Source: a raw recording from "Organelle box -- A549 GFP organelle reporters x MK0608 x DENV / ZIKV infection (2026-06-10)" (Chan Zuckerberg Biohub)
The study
Live human A549 lung adenocarcinoma cells carry one GFP organelle marker and one mCherry virus reporter. They are filmed with or without dengue or Zika virus, in MK-0608 (an inhibitor of viral genome replication) or its solvent DMSO.

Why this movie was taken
It is one of 16 fields from well D1, dengue virus plus 30 µM MK-0608; comparison wells are dengue with DMSO, and uninfected with either. Top left: GFP-SEC61B, endoplasmic reticulum. Top right: label-free phase, one plane. Bottom left: mCherry reporter pAL40, the dengue infection sensor; from general knowledge, not the record, such sensors are anchored in the endoplasmic reticulum and enter the nucleus once the viral protease cuts them. Bottom right: merge, GFP green, mCherry magenta. Spinning-disk confocal; 4 frames at 0, 6, 12 and 18 h after the first; filming began a few hours after virus was added, dose not given. 0.352 µm per pixel. GFP is a maximum projection that may miss part of the cells' depth. Contrast is fixed, gamma 0.7; bright parts can saturate. Bleaching, drift and focus are uncorrected, and cells can move, divide or detach unseen between frames. Fields may overlap.

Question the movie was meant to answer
In cells given dengue virus and MK-0608, do the sensor's location, the endoplasmic reticulum or the cells change over 18 h, and in how many cells?

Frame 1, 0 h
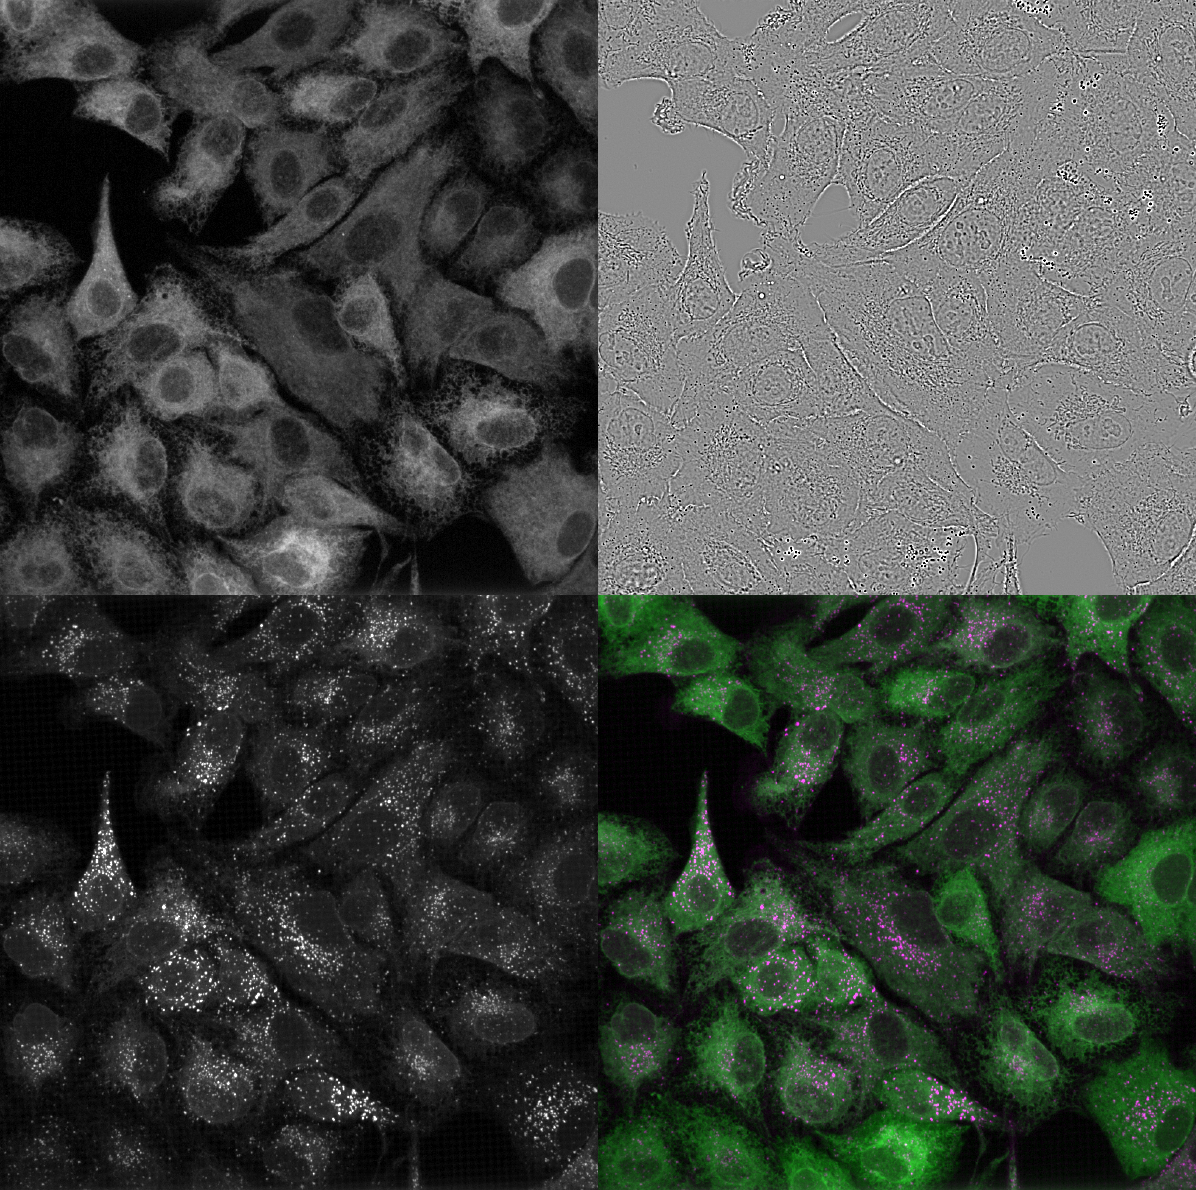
These A549 cells carry an endoplasmic reticulum (ER) that dengue virus would turn into its factory. SEC61B, part of the channel that feeds new proteins into the ER, marks a continuous network: dense sheets around each nucleus, the nuclear envelope, and a lacy periphery of tubules in the thinner cell margins. In dengue infection generally, the incoming RNA is translated at this membrane, the NS2B-NS3 protease cuts the viral polyprotein, and NS5 copies the genome in remodelled ER. MK-0608, a nucleoside analogue, should block that copying, leaving too little protease to cut many sensors and send mCherry into nuclei.

At this point the roughly 40 cells look unperturbed by virus. They are spread in a nearly confluent layer with a few gaps, nucleoli are visible in phase, and I see no clearly rounded, dying cells. Sensor signal stays outside the nuclei, which are dark against a faint cytoplasmic haze and nuclear rim. Much of it sits in puncta, often clustered beside the nucleus; these are probably lysosomes holding acid-resistant mCherry, though sensor aggregates are possible. Sensor and SEC61B levels vary between cells, probably through expression. Absent nuclear sensor cannot yet separate drug block from early infection or no infection.

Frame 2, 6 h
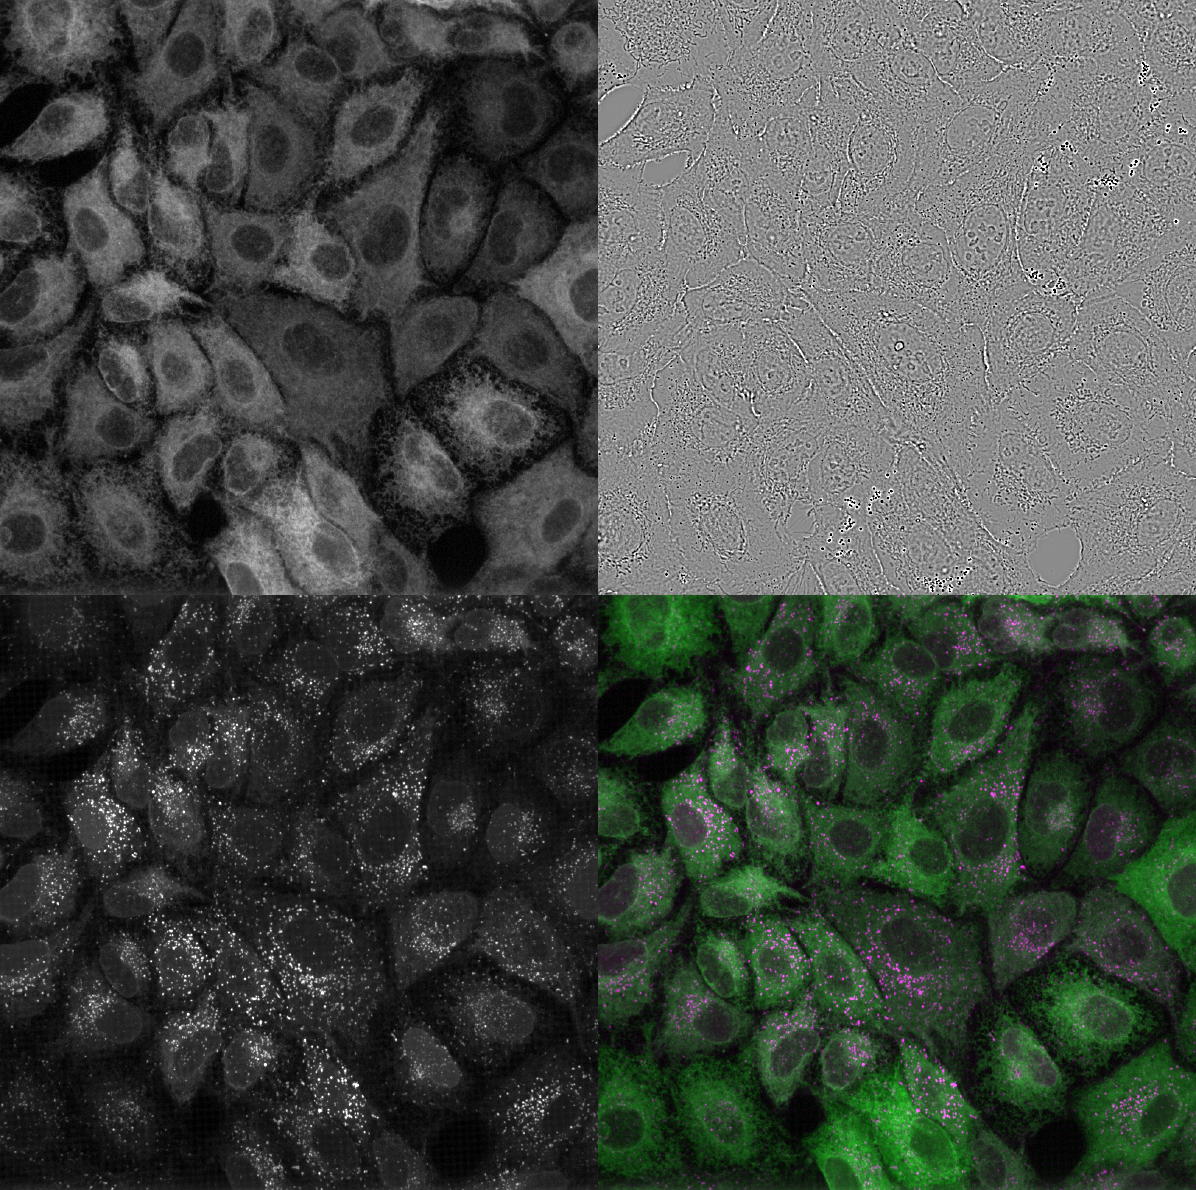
The epithelial layer is closing its gaps: A549 cells have spread and crowded into the open space at upper left, leaving only small holes. More, smaller cells now fit in the field, so migration and probably some unseen divisions contributed, and I see no wave of rounding or detachment. The ER held its architecture through this. The large, weakly expressing central cell and the two cells with lacy peripheries beside it keep their SEC61B pattern. In one cell SEC61B and sensor puncta now gather in the hollow of an indented nucleus; a crowd of organelles around the centrosome could explain that as well as early viral remodelling.

Dengue protease may have begun to act in a few cells. Most sensor remains in puncta outside nuclei, but roughly three to five of about 48 nuclei are now brighter than their cytoplasm. The clearest, about 2.6 times brighter, belongs to one of the lacy-edged cells, so cleavage is more likely there than haze from above or below; the fainter ones stay doubtful. In dengue fields without the drug, about half or more of the nuclei are already filled at this time, so the scarcity here fits MK-0608 holding protease low better than simply early infection, though only one well of each was compared.

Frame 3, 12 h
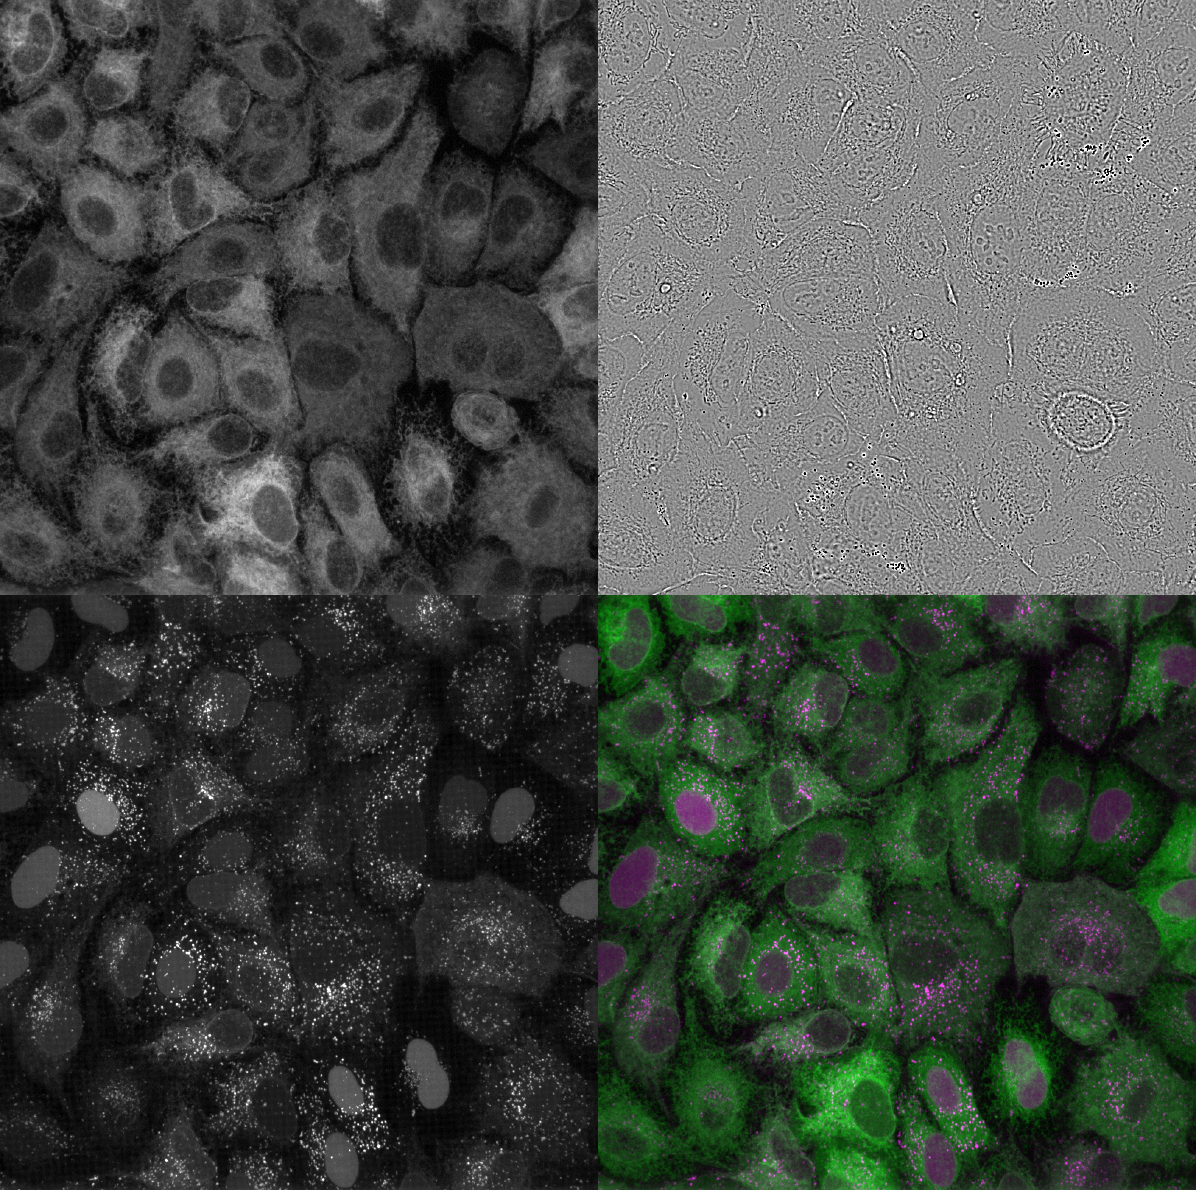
Dengue protease is now probably active in a large minority of these cells despite MK-0608. About 20 of roughly 50 nuclei are clearly filled with sensor, brighter than their cytoplasm, and up to ten more are fainter. In one lacy-edged cell the cytoplasmic haze has dimmed several-fold as its nucleus filled, which fits cleavage freeing mCherry from the ER; its nucleus was already the clearest candidate at 6 h. Puncta persist outside the nuclei, as expected for a lysosomal or aggregated pool. Translation of incoming genomes could supply the protease, or copying may be incompletely blocked. Uninfected fields, with or without the drug, show no such filling, and dengue fields without the drug have nearly every nucleus filled by now, so the drug seems to have slowed this rather than prevented it.

Positive cells remain spread with largely intact SEC61B networks, whereas the drug-free dengue fields already show bright SEC61B masses beside many nuclei. The large central cell stays negative. Where the second lacy-edged cell lay, a rounded cell now shows no clear nuclear sensor; that cell has probably rounded up, for division or from stress. A weakly expressing cell at upper right has also lost its nuclear outline and pulled back on retraction fibres, probably entering mitosis. Neighbours have closed the remaining gaps.

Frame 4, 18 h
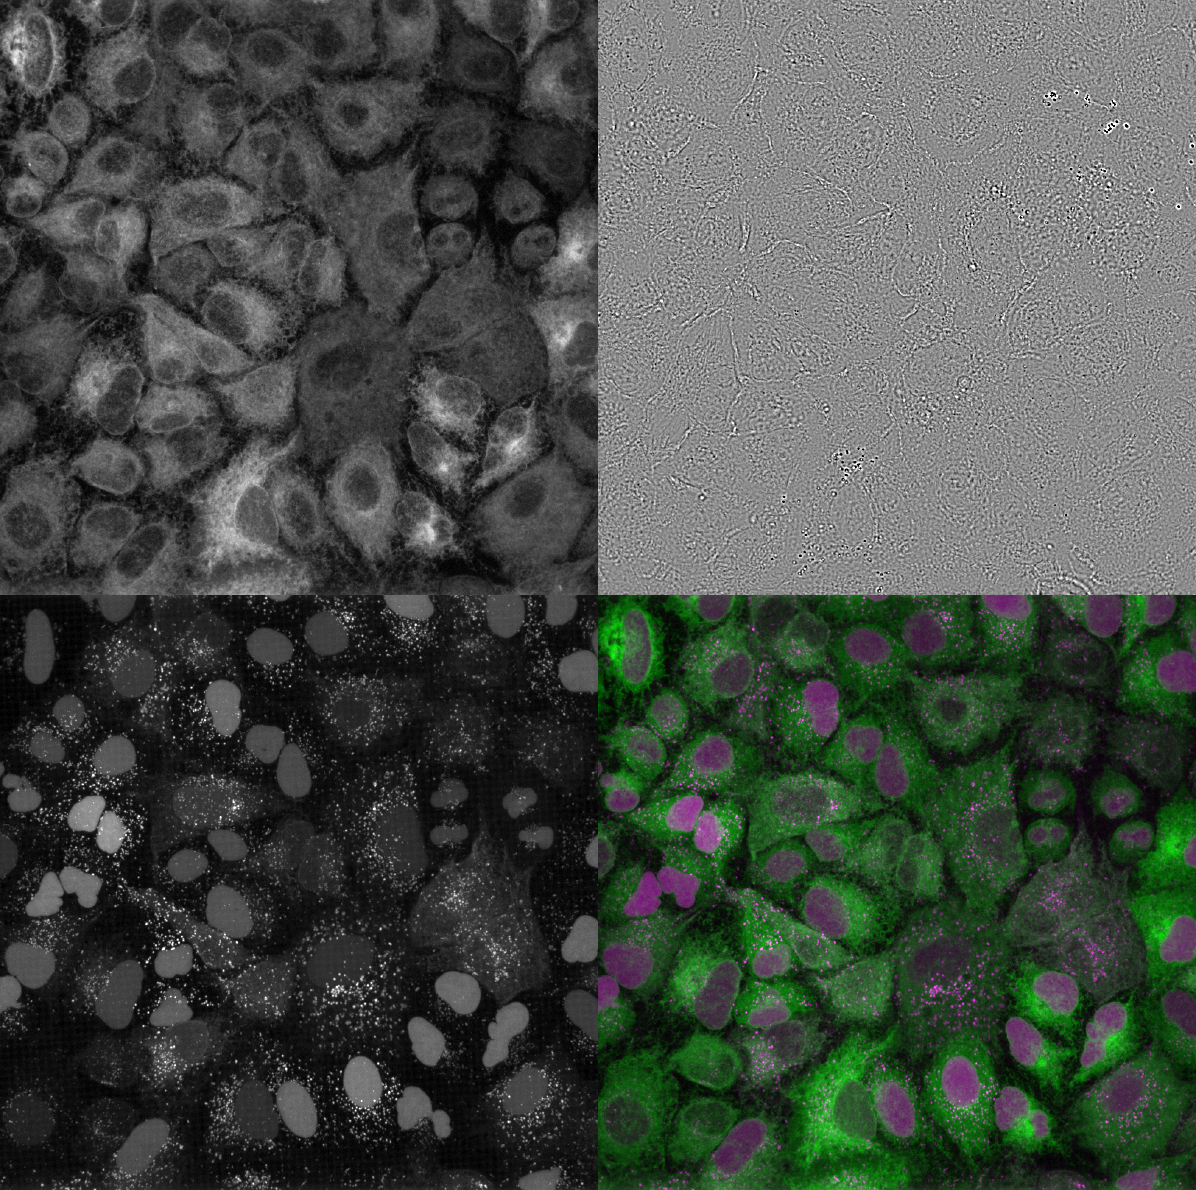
Nuclear sensor has spread from a minority to most of the layer: roughly 45 of about 65 nuclei are now clearly brighter than their cytoplasm, most of them several-fold, and some ten more are faint. This suggests dengue protease is reaching more cells despite MK-0608, by delayed expression or incomplete block. Virus-independent cleavage is unlikely, because uninfected cells show no such filling, with the drug or without; dengue-infected cells without the drug reached this stage about 6 h earlier. The large central cell's nucleus is now moderately filled; the large hazy cell beside it, with a new internal boundary, remains negative.

Sensor-positive cells probably keep dividing: paired bright nuclei replace single ones at left, and four small cells replace two neighbours at upper right, one bright and one fainter at 12 h. These four nuclei are at least as bright as the parents' were. Daughters would inherit sensor, so not every positive nucleus need be a separate infection.

Four positive cells at lower right stand where the lacy-edged cell and the rounded cell were, so both probably divided. SEC61B packs densely beside their indented or lobed nuclei, and a few cells at the edge of the field look similar. Dengue-infected cells without the drug form such masses in much of the layer and uninfected cells hardly at all, so viral ER remodelling is likely, though recent division may add to it. No death wave appears, though phase is poorly focused here.

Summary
In these A549 cells, SEC61B marks the ER membrane on which dengue virus generally makes its proteins and copies its genome. The sensor is presumably anchored there until viral protease frees its mCherry to enter the nucleus, as in a similar published dengue reporter [PMC9640912]. MK-0608 should limit genome copying and so, indirectly, protease. At 0 h none of roughly 40 nuclei was clearly filled; most signal lay in cytoplasmic puncta, probably lysosomes or aggregates, which uninfected cells also have. By 6 h the cells had nearly closed their layer, and three to five nuclei were brighter than their cytoplasm. At 12 h about 20 of 50 were clearly filled; at 18 h, about 45 of 65. This is best explained by protease accumulating despite the drug, from translated incoming genomes or incompletely blocked copying. Uninfected fields with drug or DMSO showed no such filling, which makes virus-independent cleavage unlikely. Meanwhile the cells became smaller and more crowded, probably through division, and most kept a continuous SEC61B network without visible mass death.

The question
Yes for the sensor: no clearly filled nuclei at 0 h, three to five at 6 h, about 20 of 50 at 12 h and 45 of 65 at 18 h, with faint ones besides. These counts are approximate, and cells entering, leaving or dividing make them unequal to separate infections. The ER changes little in most cells; at 18 h four positive cells at lower right and a few at the field edge pack SEC61B beside their nuclei. The layer fills in by 12 h, when one cell is clearly rounded and another looks mitotic. Compared with two dengue fields in DMSO, the drug seems to delay rather than prevent the response: those fields have about half or more of their nuclei filled at 6 h and nearly all at 12 h. ER condensation is held back more strongly, with about 20 bright SEC61B masses per DMSO field at 12 and 18 h against about four here at 18 h. A second field of the drug well behaves much like this one. Each condition was sampled from one well, so well-to-well differences in virus dose or cell state cannot be excluded.

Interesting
1. Sensor-positive cells probably divide. Bright paired nuclei appear at left by 18 h; four small cells at upper right replace two positive cells, and four at lower right replace the lacy-edged cell and the rounded one. The daughters' nuclei are as bright as, or brighter than, their likely parents', so freed mCherry seems to re-enter nuclei after division while cleavage continues. Confidence is moderate; imaging every 10 to 15 minutes with a DNA dye would test it.

2. Several positive nuclei are lobed or indented at 18 h, some with dense SEC61B in the hollow. Dengue-infected cells in DMSO show the same pairing in much of the layer, so the dense SEC61B is probably viral remodelling. Lobed nuclei alone also occur in uninfected cells given MK-0608, so they may instead reflect a crowded centrosome region or faulty or recent mitosis. I am sure of the shapes, not the cause. Staining for double-stranded RNA, centrosomes and lamin would separate these.

3. The large hazy cell beside the central one lies where two neighbours met at 6 h, has two dark nuclei and no visible boundary at 12 h and an internal boundary at 18 h, yet stays negative among positive neighbours. It may be uninfected, resistant or late, and either dividing or two overlapping cells. Confidence is low; longer tracking, z-stacks, a membrane marker and NS3 staining would help.

